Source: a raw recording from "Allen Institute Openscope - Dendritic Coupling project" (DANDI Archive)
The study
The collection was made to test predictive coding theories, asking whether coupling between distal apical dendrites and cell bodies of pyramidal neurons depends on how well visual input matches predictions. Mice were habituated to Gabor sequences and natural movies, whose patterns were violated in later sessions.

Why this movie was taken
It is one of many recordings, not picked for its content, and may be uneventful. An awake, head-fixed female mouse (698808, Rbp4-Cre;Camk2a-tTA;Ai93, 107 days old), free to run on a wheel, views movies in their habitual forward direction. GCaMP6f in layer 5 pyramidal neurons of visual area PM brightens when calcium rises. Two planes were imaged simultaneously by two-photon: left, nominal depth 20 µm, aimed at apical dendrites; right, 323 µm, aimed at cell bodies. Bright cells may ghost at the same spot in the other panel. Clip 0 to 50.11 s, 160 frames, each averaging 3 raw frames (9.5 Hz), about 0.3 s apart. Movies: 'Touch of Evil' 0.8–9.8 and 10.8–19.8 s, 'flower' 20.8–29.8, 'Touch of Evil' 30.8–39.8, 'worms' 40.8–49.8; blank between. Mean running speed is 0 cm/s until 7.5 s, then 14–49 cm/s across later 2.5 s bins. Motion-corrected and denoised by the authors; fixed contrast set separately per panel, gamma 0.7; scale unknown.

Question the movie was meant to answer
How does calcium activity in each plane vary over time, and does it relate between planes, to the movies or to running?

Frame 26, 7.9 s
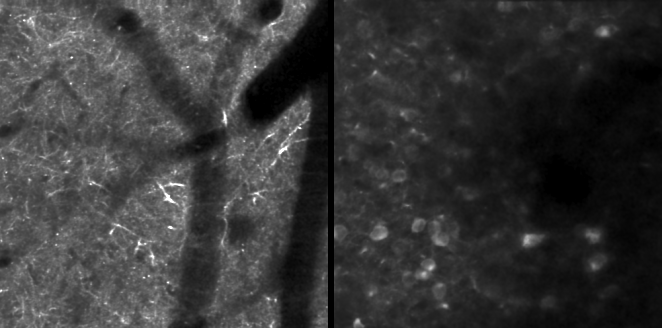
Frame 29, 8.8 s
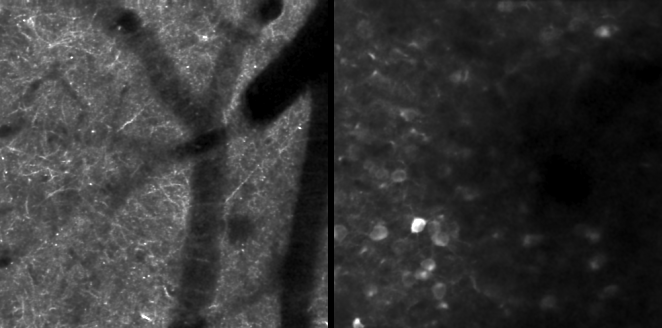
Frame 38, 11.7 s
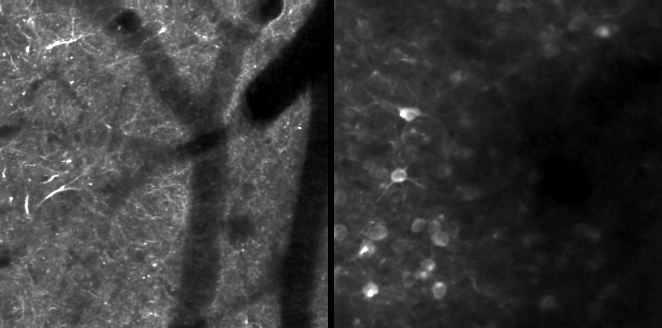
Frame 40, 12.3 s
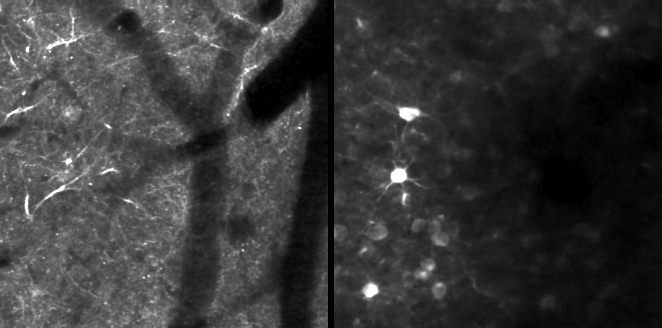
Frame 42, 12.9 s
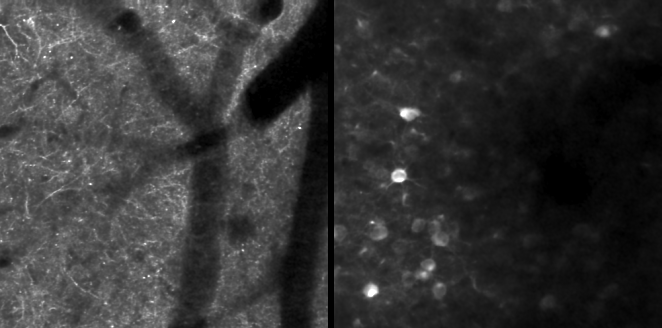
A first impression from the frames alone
An unreported compact structure lights 7.1–8.0 s into all three 'Touch of Evil' showings. The close-ups show this spot faint at 7.9 s, bright at 8.5 s and still present at 8.8 s, then lit again at 18.6 s and 38.4 s. These are about 7.1–8.0, 7.8 and 7.6 s after film onset. It is not evident in most other close-ups. It is lit at 8.5 s, before the lower-group soma flares at 8.8 s, and again at 18.6 s, before that soma's reported 18.9 s flare. The notes describe the soma's scene-locked flare but not this earlier element. Its size suggests a dendrite or trunk in cross-section (inference). A short film-locked chain of two cells would be more informative than one repeated soma.

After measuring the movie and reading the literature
Same spots light late in each film showing
In one 50-second recording from one mouse, a tiny spot in its visual cortex and at least five other spots or cells lit up about seven to eight and a half seconds into each of three showings of the same film, but the four that could be traced did not do so in two showings four days later, when the mouse was standing still.

The observation holds. A spot about 4 px wide near the left edge of the deep plane brightens in 3 of 3 showings of 'Touch of Evil', 7.3 to 7.7 s after onset, and stays dark in the single showings of two other films. Its showings agree with r=0.89; allowing for its choice from 132 elements, p=0.013. Each frame averages three raw frames from a motion-corrected, denoised recording. That blurs timing to about 0.3 s and limits every lag below, but averaging cannot place an event at the same film time three times. Motion, repeated frames and crosstalk were checked and do not account for it. The 50 s excerpt is the larger limit: three showings are few.

What came out against the film reading comes first. In the same field four days later, with the mouse still, 0 of 4 traceable elements light at 7 to 8 s in either of two showings. In the main recording all three windows fall where running speed climbs by 28, 12 and 23 cm/s. Rises of 15 and 12 cm/s elsewhere bring nothing from the spot, but speed is given only as 2.5 s means, so film and acceleration cannot be separated for the spot.

Film locking in this recording is still broader than the running rises. Of 132 elements, 25 repeat across showings above r=0.5, against 2.9 under joint shifts, and 15 of the 96 that peak before 6.5 s do so, against 2.3 (both p=0.0013).

The two-cell chain is not established. The spot rises before the soma in 4 of 4 events, including one on the later day, so the order is steady. The lag runs from 0.24 to 0.96 s, at least four other elements join, and spot and soma are unrelated outside the windows (r=0.07). Elements that each keep their own time in the film would give the same order. That the spot is a dendrite or trunk is inferred from size alone.

On the later day the four elements light together once, with the mouse still. Against quartets equally co-active on the first day this is unusual at 0.029, on one event picked afterwards. Ensembles lasting weeks are known in layer 2/3.

The nearest known result is PMC8397750: precise, sparse episodes to this film in V1, with gain that changes over weeks. Film fields in AM and PM are also known. What is left is one more case, in a layer 5-labelled plane of PM, in one mouse.

It would be settled by the full sessions, with running at frame rate and showings split by whether the mouse accelerates.

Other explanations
1. Running acceleration or arousal, or running gating a film response (about 28%). For: mean speed rises by 28, 12 and 23 cm/s in the bins at 7.5, 17.5 and 37.5 s, as large a sum as only 0.3% of random bin triples (post hoc); in P111 speed is 0 and locking absent. Against: rises of 15 (12.5 s) and 12 cm/s (42.5 s) bring no event in the spot; rank correlation with speed change is 0.19, p=0.45; the group lights at 0 cm/s in P111.
2. A chain, spot before soma and linked to it (about 6%). For: the spot's half-rise precedes the soma's in 4 of 4 events, including the P111 event (31.76 and 32.00 s); (444,305) precedes both in all four. Against: the lag runs from 0.24 to 0.96 s, at least four other elements join, correlation of spot and soma outside the windows is 0.07, and (343,60) changes place in the order (7.45 against 7.2 s in the main recording, first in P111). The P111 lag is under one frame.
3. Spot and soma belong to one neuron (about 4%). Against: r=0.37 overall, whereas layer 5 trunk, tuft and soma are usually highly correlated. The spot and other elements could still share a neuron.
4. Motion, crosstalk or processing artefact (about 2%). Against: a check.

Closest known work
Nearest: PMC8397750 (opened): V1 layer 2/3 neurons show sparse episodes at precise times in a 30 s 'Touch of Evil' clip, unstable in gain over weeks. Same: film-locked episodes, change over days. Differs: V1, layer 2/3, clip length, somata. Left as new: only the instance, a small process and neighbours in layer 5-labelled PM, in one recording. In that paper episodes stay precise in time over weeks; here 0 of 4 elements kept their film time over four days.
PMC10619982 (opened): movie-fields for 'Touch of Evil' in 97% of thalamo-cortical units including AM-PM. Differs: electrodes, no dendrites.
PMC8397766 (opened): responses to the same film drift over weeks in V1.
PMC8376248 (opened): layer 2/3 ensembles stay together for weeks, with gratings and blank screen.
PMC6974354 (opened): layer 5 trunk, tuft and soma highly coupled in V1; bears on rival 3.
PMC8967903 (not opened; abstract seen): running changes activity and coding in higher visual areas.

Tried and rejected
My first draft said the soma led the spot in P111, comparing a soma jump with the spot's peak. Measured as half-rise, the spot leads there too (31.76 and 32.00 s). The claim is withdrawn and the chain rival raised.
The first locking count (16 to 17 of 132 at p<0.01 against 1.3) treated elements as independent; the joint-shift test replaces it. Single shifts reach 23 elements above 0.5, so the null is wide, and the 28 film steps limit p to 0.0013.
Locking in two-showing movies (P111; 655580 at P108): nothing passed p<0.01 for 'Touch of Evil', but two showings and 28 shifts cannot reach 0.01, so this is uninformative. The direct traces show the absence in P111.
Mouse 655580 at P106, four showings: 4 of 171 pass against 1.7 expected, peaks at 1.3, 2.5, 7.2 and 8.5 s; too few to claim.
Residual pixel motion as a running clock: did not track speed.
Correlation maps for a parent cell: no connecting process seen.
In a check the entry labelled B matched another element 16 px away; (444,305) measured directly gives r=0.85, p=0.0077.

